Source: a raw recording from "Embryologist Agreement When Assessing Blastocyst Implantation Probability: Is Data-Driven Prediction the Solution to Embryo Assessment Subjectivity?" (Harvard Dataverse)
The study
Embryologists and a model graded videos of human IVF embryos for implantation probability, and their agreement was examined. There are no treatment or control groups; this embryo's grade and outcome are not given.

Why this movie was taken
It is one recording of many, collected for grading and not chosen for what it shows; it may be uneventful. One living human embryo lies in a round microwell of a time-lapse incubator (EmbryoScope-type, inferred). Grey is label-free transmitted light at one focal plane; the large ring is the well wall. No treatment or stimulus is recorded; insemination method and culture conditions are unknown. 474 frames, about 15 min apart, from 1.5 h to 119.8 h on the instrument's clock (zero inferred to be insemination); frame 100 = 26.2 h, 200 = 51.2 h, 300 = 76.3 h, 400 = 101.2 h. Pixel size is unknown. The 659 source frames were resampled to even steps, so an occasional frame repeats; a later part without the embryo was cut. Compressed video, shrunk to 360 px, bottom-corner labels blanked, not registered. Abrupt whole-field changes of position, focus or brightness are probably instrument or dish handling.

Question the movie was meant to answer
What changes can be seen in this embryo over the recording, and when, that an observer could use to grade it?

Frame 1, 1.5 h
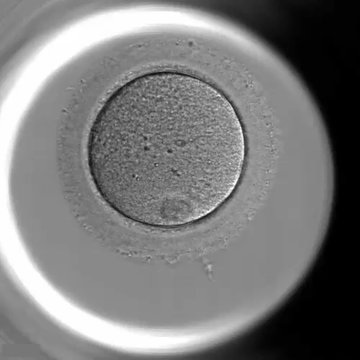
The system is a single human egg, probably just inseminated, carrying the stored maternal RNAs, proteins and mitochondria that will run its first days. Around it lies the zona pellucida, a glycoprotein coat that holds the later blastomeres together. Normally sperm entry triggers calcium oscillations, the egg completes meiosis II and extrudes a second polar body, and two pronuclei form, meet and break down before first cleavage at roughly a day. Reductive divisions, embryonic genome activation around the four- to eight-cell stage, compaction and blastocyst formation typically follow by day five. The recording tests whether, when and how evenly this embryo passes those steps, which is what graders score.

At 1.5 h the egg is one round, intact cell with evenly granular cytoplasm and a few small inclusions. No pronuclei can be seen, as expected this early, so fertilization is unproven. The cell nearly fills its coat, leaving little perivitelline space. An oval, textured patch near one edge may be a polar body lying over or under the egg, though a cytoplasmic feature is possible. Only scraps, probably of cumulus-corona material, cling to the zona; such early stripping suggests ICSI, but that is a guess.

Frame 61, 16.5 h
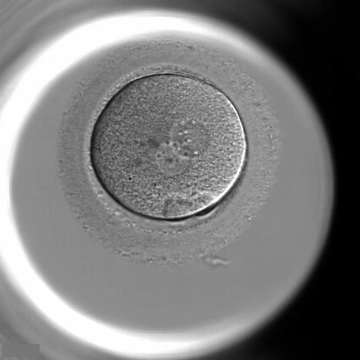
The egg has been activated and is now a zygote with two pronuclei, the pattern expected of normal fertilization. At 3.0 h a second small body appears beside the earlier oval patch, most simply the second polar body released as meiosis II ended; this strengthens the reading of that patch as the first. The egg also draws in slightly, opening perivitelline space there.

By 8.5 h granules cluster off-centre inside a faint nuclear outline, and by 9.5 h two touching pronuclei are distinct. They enlarge by 14.0 h, probably as chromatin decondenses and the envelopes import protein, and shift toward the cell centre by 16.5 h. In other human zygotes, dynein moves pronuclei along microtubules from the sperm centrosome. The spots inside are probably nucleolar precursor bodies, some gathered near the shared border, where chromosomes cluster before mitosis. Which pronucleus is paternal cannot be told. Both remain intact, so mitosis has not begun.

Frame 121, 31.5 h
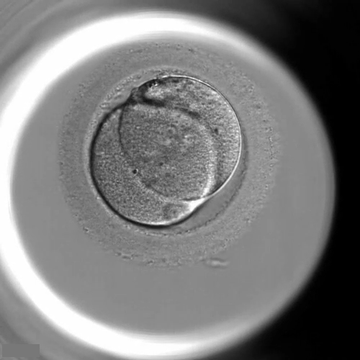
The zygote completes its first mitosis and becomes a two-cell embryo. The pronuclei stay side by side through 21.8 h, then vanish by 22.3 h while the cell is still round: their envelopes have broken down, presumably under CDK1-cyclin B activity, freeing both parental genomes for the spindle. The cell elongates at 24.5 h, an actomyosin furrow cuts in at 24.8 h, and by 25.0 h two blastomeres of similar size are separate. Both steps are a little earlier than the averages for implanting embryos in one series, about 24 and 27 h [PMC4074839]. The cleavage plane meets the surface near the polar bodies.

At the opposite end of the furrow, a rough cluster is distinct by 26.5 h and persists to 31.5 h, probably a few cytoplasmic fragments, though folded membrane is possible. Afterwards the blastomeres settle together and overlap more in this view, without dividing again. At 29.0 h two round, nucleus-like outlines reappear, as expected of interphase. They lie where the cells overlap, so one nucleus per cell is plausible, but binucleation of one cell, which graders mark down, cannot be excluded.

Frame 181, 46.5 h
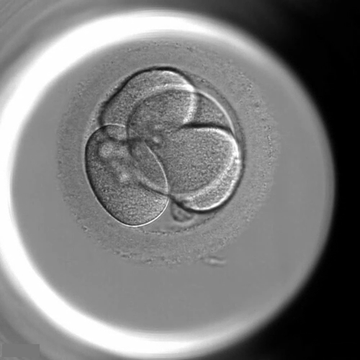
The embryo has completed its second round of cleavage and reached four cells. The two nucleus-like outlines in the overlap are still seen at 33.0 h and gone by 34.0 h while both cells remain whole, consistent with envelope breakdown before mitosis. One cell has divided by 35.0 h, giving three, and by 35.5 h four fairly even blastomeres lie at different depths. Nearly synchronous division about 10.5 h after the first is in the usual range and argues against abnormal direct cleavage.

No further division follows through 46.5 h, so the cells are probably in interphase, although they shift against one another by the end. One blastomere shows two clear round patches from about 38.5 h, and perhaps three by 46.5 h. Multinucleation, vacuoles or a nucleus in an overlapping cell could explain them. The small body exposed between two cells is probably a polar body. The earlier surface cluster is carried inward as the cells divide: rough, speckled material lies where the blastomeres meet from 35.5 h and is less distinct by the end.

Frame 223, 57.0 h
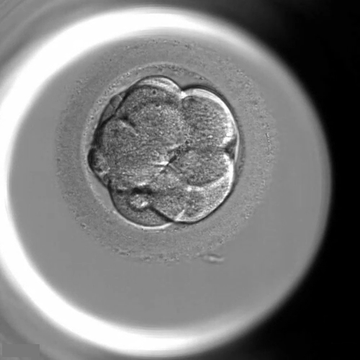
The embryo passes through its third round of cleavage, then its blastomeres begin to draw together. Furrows cut in between 47.3 and 47.8 h, and by about 51.5 h roughly eight cells are present, though overlap prevents an exact count. This quick, fairly synchronous round, starting about 12 h after the second, is ahead of the average eight-cell time near 60 h for implanting embryos in one series [PMC4074839] and favours a good grade.

The round patches in one blastomere spread and lose their outline from 46.8 h as that cell divides. Envelope breakdown of extra nuclei would explain this. However, small vesicle-like outlines lie at its rim at 47.5 h and inside a clear bleb on the same flank at 47.8 to 48.0 h, so vacuoles or vesicles shed into fragments are at least as plausible. Small bodies persist along that flank, probably limited fragmentation, perhaps including a polar body.

From 55.3 to 57.0 h the cells flatten together, several borders blur, and the mass pulls in from the zona. This may be early, partial compaction, in which E-cadherin adhesion and actomyosin tension widen contacts. Human embryos usually compact later, so transient adhesion or preparation for further mitosis remains possible.

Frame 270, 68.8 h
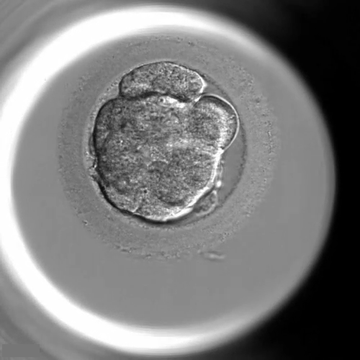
The embryo tightens, loosens for what is probably its fourth round of cleavage, then compacts again. Through 61.0 h the blastomeres flatten until most borders are lost. From 62.5 h they round up and clefts reopen, and by 66.8 h they are distinct and rearranged, some apparently smaller. Cells in mitosis normally round up as their cortex stiffens and contacts weaken, so division explains this best, though overlap prevents a count and no furrow can be followed to completion. The earlier tightening was therefore transient, not the start of lasting compaction.

By 68.8 h most cells have merged into one smooth-edged mass, a rapid change over about 2 h. E-cadherin contacts and cortical actomyosin tension probably drive it, early for a human embryo. As the mass tightens, one elongated cell, or perhaps two, abruptly caps it at 68.5 h behind a sharp cleft, either squeezed out or brought into view by a turn of the mass; another bulges from the side. They may join later or be excluded; in other human embryos, excluded cells are often chromosomally abnormal. Small fragments also lie outside the mass, so compaction is still partial.

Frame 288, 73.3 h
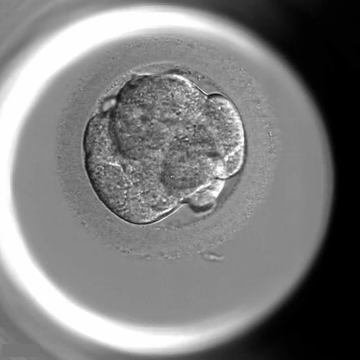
The embryo tightens further, then partly loosens again, so the compaction at 68.8 h was also reversible. By 69.5 h the main mass is smooth and nearly borderless, and the side bulge is drawn almost flat. From about 70.3 h a cell on that flank swells outward again, and by 71.0 h a broad lobe protrudes on the opposite side. By 71.8 h clefts and a smaller rounded cell are distinct, and they remain so at 73.3 h.

Adhesion and cortical tension are probably still fluctuating. Further mitoses, in which cells round up and loosen contacts, could explain the reopening, but no complete division can be followed. From about 72.8 h a line crosses the side cell and another crosses the broad lobe; either may be a furrow or an overlapping border.

The cap cell flattens against the mass and is no longer separate by 73.3 h. Incorporation or displacement out of view is possible, which weakens the case for exclusion. Small bodies remain outside, one now looking larger, perhaps a fragment or part of a cell.

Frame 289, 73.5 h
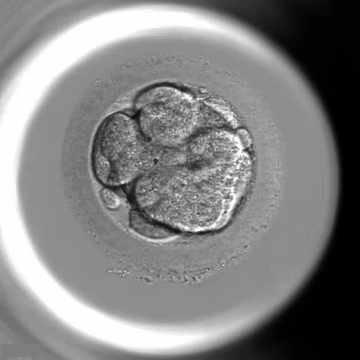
The embryo has most likely been turned, so it now presents a different face, and little of this sudden change can be read as development. The well and the debris around the zona shift along with the cells in about 15 min, which suggests the dish was handled, perhaps for a day-three medium change or for assisted hatching, in which a gap is cut in the zona. Another embryo in this collection shows such a gap by about 72 h and later herniates through it; here the zona shows no such gap in this plane, though one above or below focus would be missed.

From this side, deep clefts divide the embryo into about three broad lobes, while many borders within them stay indistinct. Adhesion is therefore probably patchy, as expected of partial compaction. Handling or cooling could also have loosened contacts, or some cells could be rounding for mitosis, but no blastomere can be matched across the turn to test this.

An oval body and a larger, flattened granular one lie outside the lobes, probably fragments or a small excluded cell. The flattened one could be the earlier cap cell, so its apparent incorporation at 73.3 h should be treated as unproven. No cavity is visible.

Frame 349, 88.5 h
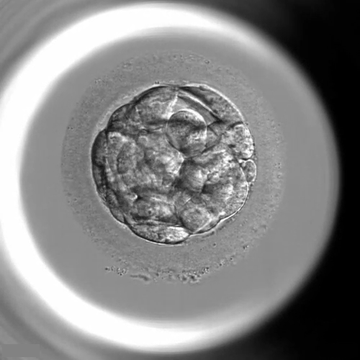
The embryo progresses from a lobed, partly compacted mass to a morula that is probably beginning to cavitate. Through 78.5 h its lobes bulge and rearrange, and by 83.5 h most clefts have softened into a broad, blurred mass, so adhesion again dominates. By 86.0 h many smaller cell outlines are distinct. Further cleavage probably contributes, but no single division can be followed.

By 88.5 h thin, flattened cells lie along the rim, a clear pocket separates some of them from a rounded cell or vesicle, and the embryo nearly fills its zona. This suggests outer cells becoming trophectoderm: Na+/K+-ATPase would drive ions, and water through aquaporins, behind tight junctions. Cavitation at this hour would be early but plausible; vacuoles or gaps between loosened cells remain alternatives until the pockets enlarge or merge.

The flattened body outside the lobes is gone from its place by 76.0 h, and the oval one after 86.0 h; either may be displaced, hidden or incorporated. A small body remains on the opposite flank.

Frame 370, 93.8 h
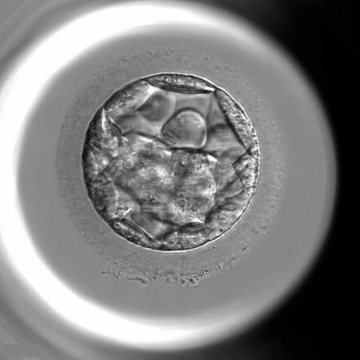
The embryo is now a blastocyst with an enlarging blastocoel, which supports the earlier reading of cavitation. The first pocket is lost by 89.5 h, when the cells crowd and bulge again; leaky junctions, mitotic rounding or contraction could explain this. A clear space beside a rounded cell returns by 90.5 h. By 91.5 h a definite cavity has opened under the rim, and it enlarges through 93.8 h, with a smaller pocket on the opposite side.

The outer cells stretch into thin arcs and the lobed outline becomes smooth as the embryo widens by nearly a tenth and presses against its zona. This fits a trophectoderm sealed well enough for pumped ions and water to build pressure. Onset near 91 h is on the early side for human embryos, about 98 h on average among implanting ones in one series [PMC4074839], and favours the grade.

The granular mass probably includes the future inner cell mass, but overlying trophectoderm prevents grading it. A round body in the cavity persists, perhaps a loosely attached cell or a vesicle. The small flank body is no longer visible, perhaps flattened or hidden.

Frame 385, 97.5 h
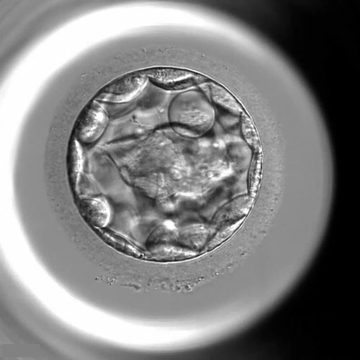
The blastocyst is expanding: fluid is now entering faster than it leaks out, and the cavity spreads around the inner cells instead of staying on one side. The embryo widens steadily by roughly a tenth in diameter, about a third in volume if spherical, and the zona looks thinner as it stretches. From about 95.5 h clear space opens along the flank, and by 97.0 h the granular mass is largely separated from that wall, drawn to a point where it remains attached. The mass is probably inner cell mass, but trophectoderm or bridging cells above or below it could contribute, so grading remains premature.

The outer cells become distinct, some thin and stretched, while a few round into the cavity by 97.0 to 97.5 h. Mitosis is possible, though no division is seen.

The round body becomes more spherical and moves toward the rim. Its clear interior with clustered granules suggests a swollen cell or vesicle, perhaps degenerating, that is not integrated into either lineage.

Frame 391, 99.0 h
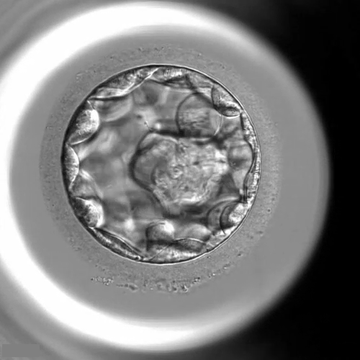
The inner mass lets go of one wall of the blastocyst and pulls itself together. Through 98.0 h it is still stretched across the cavity, tapering toward the trophectoderm. By 98.3 h the tapered end has blunted, and by 98.5 h it has recoiled into a compact, rounded mass nearer the opposite wall. So the pointed attachment noted at 97.5 h was temporary. Growing cavity tension probably broke a weakening adhesion, and cortical tension and cell-cell adhesion then rounded the cells up.

This strengthens the inner cell mass reading, with a lasting anchor likely on the opposite side, although attachment above or below the focal plane is possible. A smoother, clearer cell or lobe caps the released end by 99.0 h, probably retracted material. A fine beaded strand remains nearby, perhaps a cytoplasmic bridge or debris.

The embryo widens by about 4% to 98.8 h, as the mass is released, then gives back about half at 99.0 h, a first small contraction or leak. Some trophectoderm cells bulge inward, notably a cluster rounding from 98.0 h, perhaps for mitosis. The round vesicle-like body persists.

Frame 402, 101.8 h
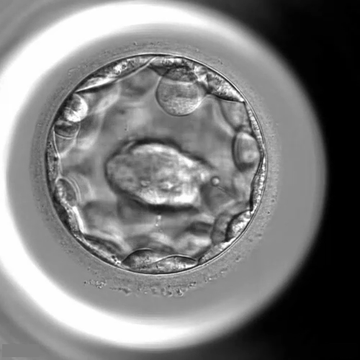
The blastocyst resumes steady expansion, and its inner mass withdraws from the remaining wall. The embryo widens by about a tenth, roughly a third in volume if spherical, while the zona thins visibly, so pumped fluid is again outpacing leakage through a well-sealed trophectoderm.

The clear cap merges into the inner mass by about 100.5 h, supporting retracted cell material. The mass then tapers toward the opposite wall and by 101.8 h is a compact oval amid the cavity, with only a small bead and fine strand on that side, perhaps the remnant of a stretched cell bridge. The lasting lateral anchor I inferred at 99.0 h now looks wrong; the mass is probably attached to trophectoderm above or below the focal plane.

The round vesicle-like body parts from the mass by 100.5 h and comes to overlap the rim. Several bulging trophectoderm cells flatten, while one on the far flank is replaced by two rounded profiles from 101.3 h, possibly daughters of a division.

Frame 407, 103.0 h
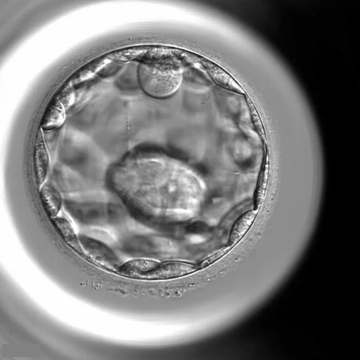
The blastocyst keeps expanding, so trophectoderm pumping still outpaces leakage. It widens by about 5%, roughly a sixth in volume if spherical, without any visible collapse, and the zona thins further. Many trophectoderm cells now form shallow lens shapes joined by thin edges; the bright rounded cell on one flank spreads along the wall. This fits a cohesive epithelium under tension, which favours the grade, although one focal plane cannot give a full cell count.

The inner mass becomes a more compact oval. Its ragged end smooths by about 102.5 h, and by 103.0 h several cell outlines show within it, suggesting a group of adherent cells, probably the inner cell mass. It remains clear of the side walls, which supports anchorage above or below the focal plane. The small bead dims but still lies between the mass and the wall at 103.0 h, while a fine beaded strand above the mass becomes distinct, possibly another stretched cell bridge.

The round body stays against the rim, its granules shifting within it, still apparently unintegrated.

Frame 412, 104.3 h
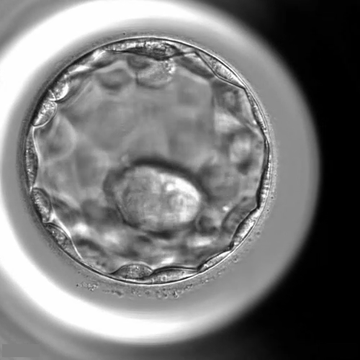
The blastocyst keeps expanding, so its trophectoderm still holds pumped fluid under pressure. It widens by about 4 to 5%, roughly 14% in volume if spherical, with no collapse, and the zona thins a little more. The inner mass stays a compact, smoother oval of similar size, so the growth is mainly in the cavity, not in the inner cells.

The clearest change is in the round body. It is taut and sharply outlined until 103.5 h, then shrinks in profile and by 104.3 h is a low, blurred mound against the rim, its granules gathered on one side. It may be spreading onto the trophectoderm, deflating, or sliding out of the focal plane; spreading would weaken my view that it is unintegrated.

From 103.5 h, two dim patches with separate borders replace one in the wall cells beside the inner mass. Division is possible, but other out-of-focus cells change together, so a slight tilt or refocus is as likely. The beaded strand fades by 104.3 h, broken or defocused.

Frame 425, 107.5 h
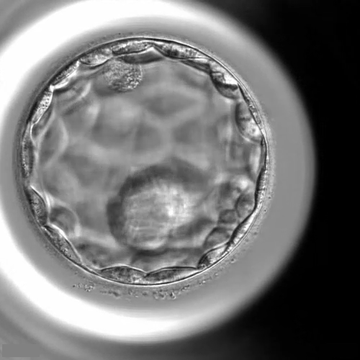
The blastocyst stops expanding and makes an abrupt small contraction. Its width is nearly level through 106.0 h, drops about 5% within the next 15 min, roughly 15% in volume if spherical, then climbs back steadily to its earlier size by 107.5 h. Such a fast fall and slower recovery fit a brief junctional leak or trophectoderm contraction followed by renewed pumping. The wall cells bulge more into the cavity, and a polygonal trophectoderm mosaic shows across it, consistent with a continuous epithelium. At 105.8 to 106.0 h, just before the drop, an out-of-focus bright patch appears just outside the zona on one flank and a bead floats nearby at 106.0 h; drifting debris or material expelled through an unseen gap are both possible.

The inner mass rounds from an oval, then blurs by 107.5 h while the rim and zona debris stay sharp. It has therefore probably tilted or moved in depth, so its apparent size is unreliable. Beside it, several small rounded profiles emerge from 106.5 h and line the wall by 107.5 h; dividing or rounding cells, or fragments, are possible.

The round body shifts along the rim and is rounded again, with granules spread throughout, so the spreading I suggested at 104.3 h now looks unlikely; a degenerating, unintegrated cell remains plausible.

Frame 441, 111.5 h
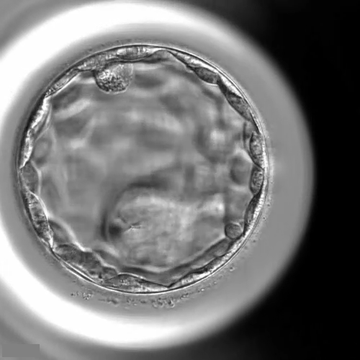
The blastocyst undergoes a partial collapse and then refills. From 107.5 to 109.3 h it narrows by about 15%, roughly 40% in volume if spherical, and by 111.5 h it is slightly beyond its former width. The earlier small dip may have been a milder version. Leakage through trophectoderm junctions, actomyosin contraction or both could let fluid out, and renewed ion pumping would restore it. Trophectoderm cells thicken and bulge as tension falls, then mostly flatten again. The outer zona debris moves much less than the embryo, so the zona probably recoils or a gap opens. Recovery shows a viable, resealable epithelium. Collapse is linked to lower ongoing pregnancy rates [PMC10546075], but definitions differ, and one study would call a loss below 50% only a contraction [PMC6993169].

A blurred bright patch sits just outside the zona on one flank from about 108.8 h and shifts along it during refilling. Drifting debris or material leaving through an unseen gap could explain it.

The inner mass shows several cell outlines at the minimum, then widens and blurs. From 108.3 h a bridge joins it to the flank trophectoderm and persists during refilling. A fine branching line appears on it from 110.3 h, perhaps a cleft or membrane fold. A small round granular cell projects from the wall beside it and is clear by 111.3 h. The large granular body persists against the rim.

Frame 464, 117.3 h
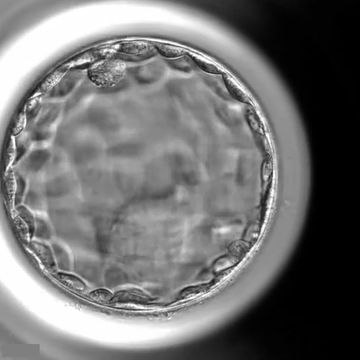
The blastocyst goes beyond its size before the collapse, so the trophectoderm has resealed and is again pumping fluid in faster than it leaks. It widens by about 8 to 10% overall, a quarter to a third in volume if spherical. Growth is modest to 113.5 h, nearly stalls until 116.3 h, then adds about 6% in width in the last hour. The rim now reaches the debris on the zona's outer surface, so the coat is stretched very thin. No breach or herniating cell is visible, so it looks fully expanded and not hatching. However, the blurred patch outside one flank fades by about 113 h and a small clump of particles lies off that flank from 113.5 h, so a small opening out of focus cannot be excluded; loose debris would look the same.

The wall holds more small, lens-shaped profiles. On the flank near the large granular body, cells bulge from 114.5 h and two adjacent rounded profiles appear by 115.3 to 116.3 h, suggesting trophectoderm division, though no furrow is followed. The small round cell beside the inner mass stays rounded throughout, too long for mitosis, so a loosely attached or dying cell is likelier.

The inner mass fades and its branching line is lost by 114.5 h, probably through moving out of focus, so loss of cells cannot be inferred and grading it is unreliable. The bridge is no longer distinct. The granular body persists, still apparently unintegrated.

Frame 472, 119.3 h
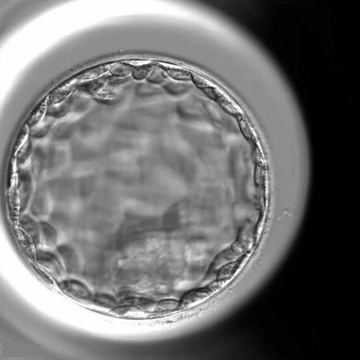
The blastocyst stops expanding and contracts abruptly without collapsing. It narrows by about 5% between 117.3 and 117.5 h, regains about half of that by 118.3 h, then holds nearly level, ending about 4% below its 117.3 h width, roughly 10% in volume if spherical. A brief junctional leak or actomyosin contraction, partly countered by pumping, would explain this. Trophectoderm cells thicken and bulge inward as tension drops. The zona shows no breach in this plane, and the clump of particles outside it has not grown, so there is no sign of hatching.

The granular inner mass regains contrast and a clearer edge from 118.3 h, supporting defocus rather than cell loss at 114.5 h; it is still too blurred to grade.

On the flank beside it, the small round granular cell that has projected from the wall since about 111 h is still rounded at 119.0 h, then partly overlapped by neighbours at 119.3 h. Rounding for some 8 h without division makes mitosis unlikely; a loosely attached or dying cell fits better. The larger granular body becomes a blurred, low patch among the wall cells, probably from shifting depth, since it reappeared after similar blurring at 104.3 h.

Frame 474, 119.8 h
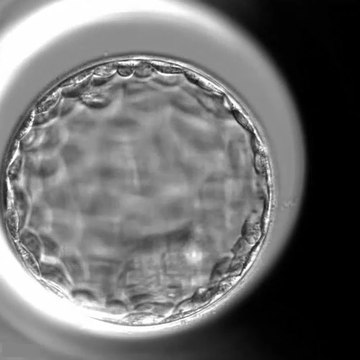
The blastocyst changes little in size, perhaps re-expanding by 1 to 2%, close to what can be resolved, so pumping and leakage are nearly balanced or pumping is slightly ahead. This fits an epithelium that still holds fluid after its small contractions. Many wall cells remain lens-shaped, some bulging and others thin. The zona stays thin with no gap in this plane, so the recording ends with a fully expanded blastocyst and no visible hatching.

The inner mass loses contrast again, while a bright spot at its edge sharpens by 119.5 h and persists; a shift in depth or a refractile inclusion could explain it. Its cell number and cohesion still cannot be graded here. On the neighbouring flank, a rounded, granular cell is again distinct among the wall cells, probably the long-rounded one overlapped at 119.3 h, but no division is seen.

For grading, timely cleavage, early cavitation and recovery after collapse are favourable; reversible compaction, fragments, an apparently unintegrated body and the collapse itself add caution. None of these shows whether it implanted.

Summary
A fertilized human egg divides without growing, then uses adhesion, polarity and ion pumping to build a blastocyst. Two pronuclei were visible by 9.5 h and gone by 22.3 h. Two cells were separate by 25.0 h, four by 35.5 h and roughly eight were present by about 51.5 h. The blastomeres drew together from 55.3 h, loosened from 62.5 h, merged again by 68.8 h and partly reopened by 71.8 h, so early compaction was reversible. After a probable handling turn at 73.5 h, a morula formed, and a definite cavity opened by 91.5 h.

The trophectoderm presumably pumped ions, drawing water in. The cavity then expanded, stretching the wall cells and thinning the zona, while a probable inner cell mass pulled free of the side walls. After an abrupt 5% contraction at 106.3 h, a larger partial collapse, about 40% of volume, reached its minimum near 109.3 h and refilled by 111.5 h; another small contraction followed at 117.5 h. The embryo ended at 119.8 h as a fully expanded blastocyst about 1.7 times the original egg's diameter, with no visible hatching.

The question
The movie answers this partly. Grading events are clear for pronuclei (9.5 to 21.8 h), two cells (25.0 h), four even cells (35.5 h), cavitation (91.5 h), expansion (97.5 and 104.3 h), partial collapse and refilling (107.5 to 111.5 h) and final expansion (119.8 h). Their timing is mostly normal to early, which favours the embryo. Unstable compaction (62.5 and 71.8 h), small outside bodies and the collapse add caution.

Cell counts beyond four, possible multinucleation or vacuoles at the four-cell stage and fragment fate remain uncertain because cells overlap in one plane. The inner mass is a compact oval at 104.3 h but blurred at 119.8 h, so its final grade is unreliable. Blurred material outside one flank of the zona during the collapse, and loose particles there from 113.5 h, may be debris or may have left through a gap out of focus. Implantation cannot be read from the movie.

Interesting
1. Compaction reversed at least twice between 55 and 72 h. Adhesion may loosen when cells round for mitosis; alternatively, cortical tension was unstable. I am confident of the reversals, less of the cause. Imaging E-cadherin, myosin and chromosomes live in donated embryos would test whether each loosening coincides with division.

2. The tapered inner mass recoiled from the wall between 98.0 and 98.5 h, leaving a fine strand nearby. It may have been stretched by cavity growth until adhesion failed, with the strand a retraction bridge. The recoil is clear, but its mechanism is a guess. Laser cutting of such bridges, or altering cavity pressure, would show whether they carry tension.

3. A round body with clustered granules persisted from about 91 h to at least 117 h, apparently unintegrated, and a smaller round cell projected from the wall beside the inner mass from about 111 to 119 h. Each could be an excluded, possibly aneuploid or dying cell, or the larger one a vesicle without a nucleus; my confidence is moderate that they stayed separate and low on identity. DNA, membrane and caspase staining, then sequencing if nucleated, would distinguish these.

